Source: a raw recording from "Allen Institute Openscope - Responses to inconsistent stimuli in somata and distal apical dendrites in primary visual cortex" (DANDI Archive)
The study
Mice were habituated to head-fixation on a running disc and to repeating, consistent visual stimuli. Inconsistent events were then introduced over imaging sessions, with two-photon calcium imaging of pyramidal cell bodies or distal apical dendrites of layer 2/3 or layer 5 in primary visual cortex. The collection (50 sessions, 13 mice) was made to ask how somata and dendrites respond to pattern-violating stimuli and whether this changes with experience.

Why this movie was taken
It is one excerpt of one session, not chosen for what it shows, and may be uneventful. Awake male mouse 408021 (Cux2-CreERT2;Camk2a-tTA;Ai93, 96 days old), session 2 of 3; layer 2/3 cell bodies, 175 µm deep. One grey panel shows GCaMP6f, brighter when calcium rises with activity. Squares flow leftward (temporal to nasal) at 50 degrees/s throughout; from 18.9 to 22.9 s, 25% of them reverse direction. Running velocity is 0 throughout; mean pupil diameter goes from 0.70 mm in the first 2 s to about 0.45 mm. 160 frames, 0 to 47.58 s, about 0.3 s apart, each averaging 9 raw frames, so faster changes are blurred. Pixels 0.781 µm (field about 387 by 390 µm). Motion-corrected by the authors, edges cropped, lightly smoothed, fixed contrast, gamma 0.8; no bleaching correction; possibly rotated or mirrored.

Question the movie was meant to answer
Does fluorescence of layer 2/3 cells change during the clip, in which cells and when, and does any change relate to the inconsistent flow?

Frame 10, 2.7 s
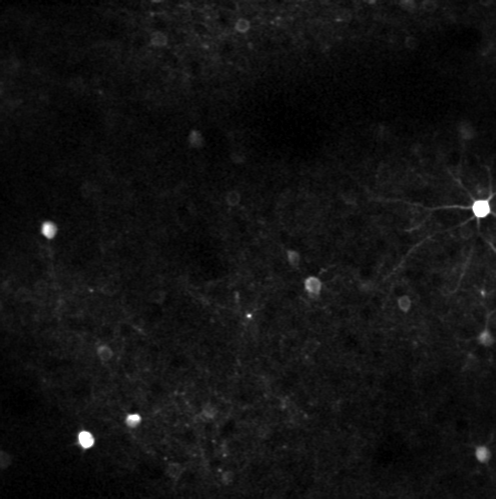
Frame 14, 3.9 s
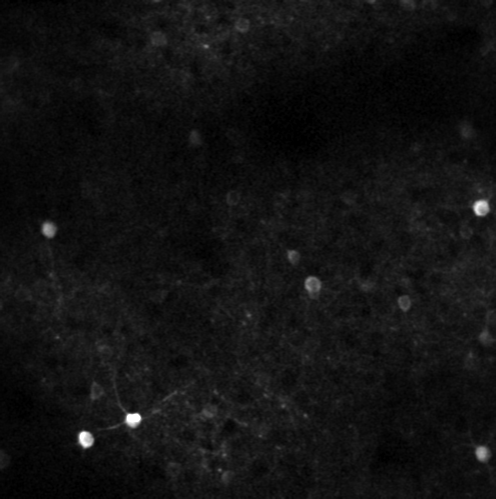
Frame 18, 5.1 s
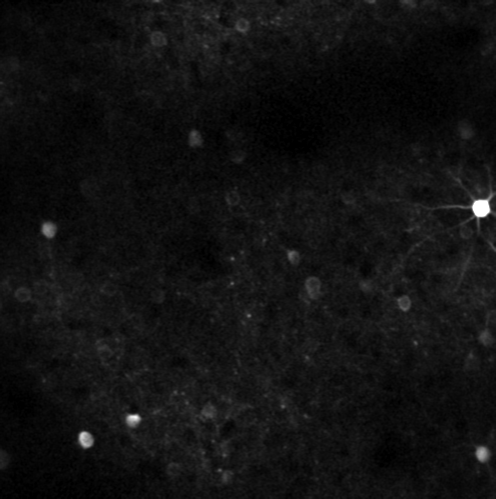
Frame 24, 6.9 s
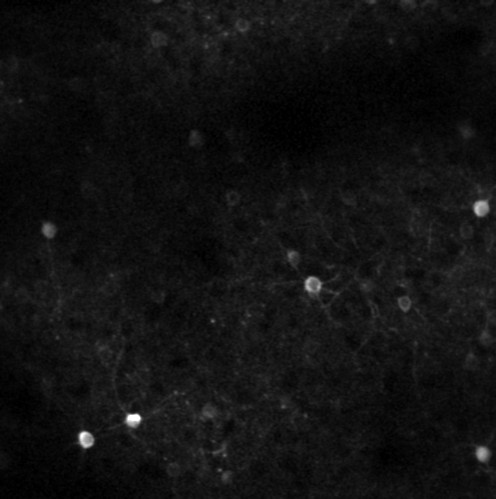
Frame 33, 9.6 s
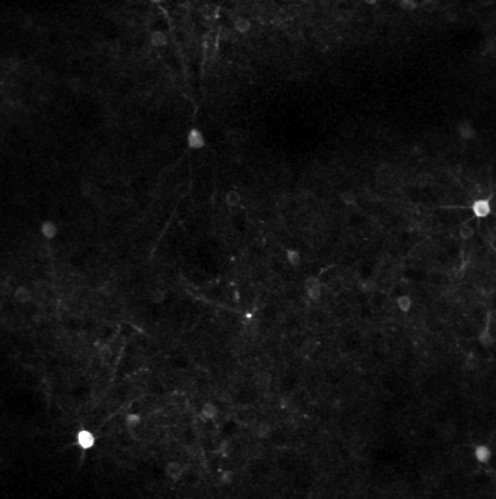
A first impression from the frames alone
The grouped bouts at 9.6 and 27.5 s reuse nearly the same set of cells and processes. Seen: at both times the vessel-margin neuron lights the same long dendrites, the central spot lights with the same branched process, and a short separate segment nearer the lower pair lights too. The spot and segment also appear together at 2.7 and 33.8 s without the vessel-margin neuron. Left-border soma near the isolated neuron is up near 9.3, 27.5 and 33.8 s. Inference: beneath the changing membership noted earlier there may be a recurring core: one out-of-plane neuron (spot plus segment) that sometimes fires with a partner group. Repeated visual input or a recurring internal ensemble could cause this. Both full repeats fall in consistent flow.

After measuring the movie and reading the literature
Scattered flashing fragments look like one hidden neuron
A bright spot and four nearby pieces of process in mouse visual cortex flash together so consistently over three sessions that they probably belong to one neuron whose cell body is out of view, while a second neuron joined them only twice, no more often than chance could explain.

What cannot be settled comes first: no z-stack links the fragments to a soma, and without square positions or the full session the cause of any joint firing is untested.

Two units repeat. At 9.6 and 27.5 s the neuron at the vessel margin fills its long dendrites while a 3 µm central spot, its branch and a detached segment brighten. The first reader saw this correctly, and also the spot and segment without the vessel neuron. Motion, duplicate frames and saturation do not account for it.

The spot and four pieces behave as one cell. The branch and two detached pieces rise in 15 of 15 spot events over three sessions of this mouse, and the reader's segment in 14 of 15. Correlations are 0.77-0.89 in two sessions; in the third, with two events, 0.54-0.80, two of them no higher than the best random patch. Without the two grouped bouts the two segments tested remain coupled to the spot (0.69, 0.85) and the vessel neuron does not (0.09). I infer an active neuron with its soma out of plane, its dendrites cut where they cross the image. Two farther pieces follow the spot unreliably (5 of 15 and 4 of 15) and are left out. Averaging to 0.3 s cannot produce such repeated co-lighting. The nearest opened result is the strong coupling of sibling branches in traced layer 5 cells of V1 (PMC6974354); nothing substantial is new.

The wider 'recurring core' is not supported. Of eight sources rising at 9.6 s and five at 27.5 s, two are shared; the others change. The vessel neuron is a different cell: it joins 2 of 7 spot events, and 2 of its own 5 events coincide, against 0.6 expected (14% of shifts). Some statistics favour a link: its amplitude correlation is first of 159 shifts. But the pair was picked from 2,211, and the movie's best pair lies below the typical chance maximum. The day before, 0 of 3 vessel events met the spot; zero is expected 71% of the time, so this adds little. In the third session the vessel neuron is silent.

Evidence against pure independence is real but general: strongly correlated pairs exceed the null (30 against a 95% limit of 23), and at the lowest threshold repeated coincidences do too (112 against 96), though not at higher thresholds. Shared state, neuropil or split sources could do this.

No relation to the inconsistent flow can be drawn from two bouts. Verdict: the co-lighting is real; the close fragments are very likely one neuron; the vessel neuron's joint appearances are most simply coincidence, with a weak or stimulus-specific link not excluded.

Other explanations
(a) Recurring ensemble or temporary coupling of spot and vessel neurons: about 15%. For: uncorrected pair p about 0.006-0.14 depending on statistic. Against: selected after the fact, no max-statistic support, partners change each event, 0 of 3 the day before. That absence has little power: if true coupling were 2 of 5, 0 of 3 would still occur 22% of the time.
(b) Shared visual input: not tested; square positions unavailable. The earlier movie used Gabors, so its lack of pairing does not exclude flow-specific co-tuning. Both bouts fall in consistent flow, but with n = 2 nothing follows; a weak spot event (frame 64, about 18.9 s) lies at the onset of inconsistent flow.
(c) General network co-activity, for example arousal: about 15%, may contribute. Against pure chance: pairs with r > 0.4 are 30 vs null 95% of 23, and 31 vs 24 after the opening seconds are dropped; frame pairs sharing at least two sources 79 vs 68; at rise threshold 4, repeatedly coinciding pairs are 112 vs null 70-96 (0 of 300 surrogates as high). At thresholds 5-10 this excess is absent (p 0.15-0.28). Low-threshold excess may include split fragments of one cell or shared neuropil.
(d) Vessel neuron and spot unit are one cell: rejected.
(e) Motion, focus, splicing: rejected for the grouped lighting. Averaging 9 frames (0.3 s) cannot make fragments fire together repeatedly, but it can make events up to 0.3 s apart look simultaneous, so 'joint' spot-vessel events may not be synchronous. Display clipping limits amplitudes of the brightest cells. The 47.6 s excerpt gives too few events.

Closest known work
Nearest: PMC6974354 (opened by keyword). Apical branches of single layer 5 neurons in awake mouse V1 correlate at r = 0.92 and mostly share global events, verified with z-stacks. Same: separate pieces of one cell light together. Differs: layer 5, traced, 120 Hz; ours is the layer 2/3 soma plane, untraced, 0.3 s. What is left as new: essentially nothing beyond one more untraced example seen over three sessions.
PMC10192216 (opened): same data and same logic about correlated segments.
PMC8376248 (opened by keyword): layer 2/3 V1 ensembles tested with circular shifts and Jaccard similarity; some last weeks, others appear in one session. Ours, with two bouts, shows no specific ensemble.
PMC6262979 (opened by keyword): assembly-detection methods with circular-shift nulls.
PMC10860604 (opened by keyword): same dataset; cites mixed evidence on soma-dendrite coupling.

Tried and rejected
First traces used positions shifted by the contact-sheet header and missed the structures; redone from difference images. Whole-frame correlation as proof of repeat: not unique to 33/93. A left-border role: not above chance. My first version put the fragment set out to 164 µm and called the lost pairing in the earlier session strong evidence; event counts and power do not support either, so both were narrowed. Source counts are upper limits on cells, since one neuron can be split.

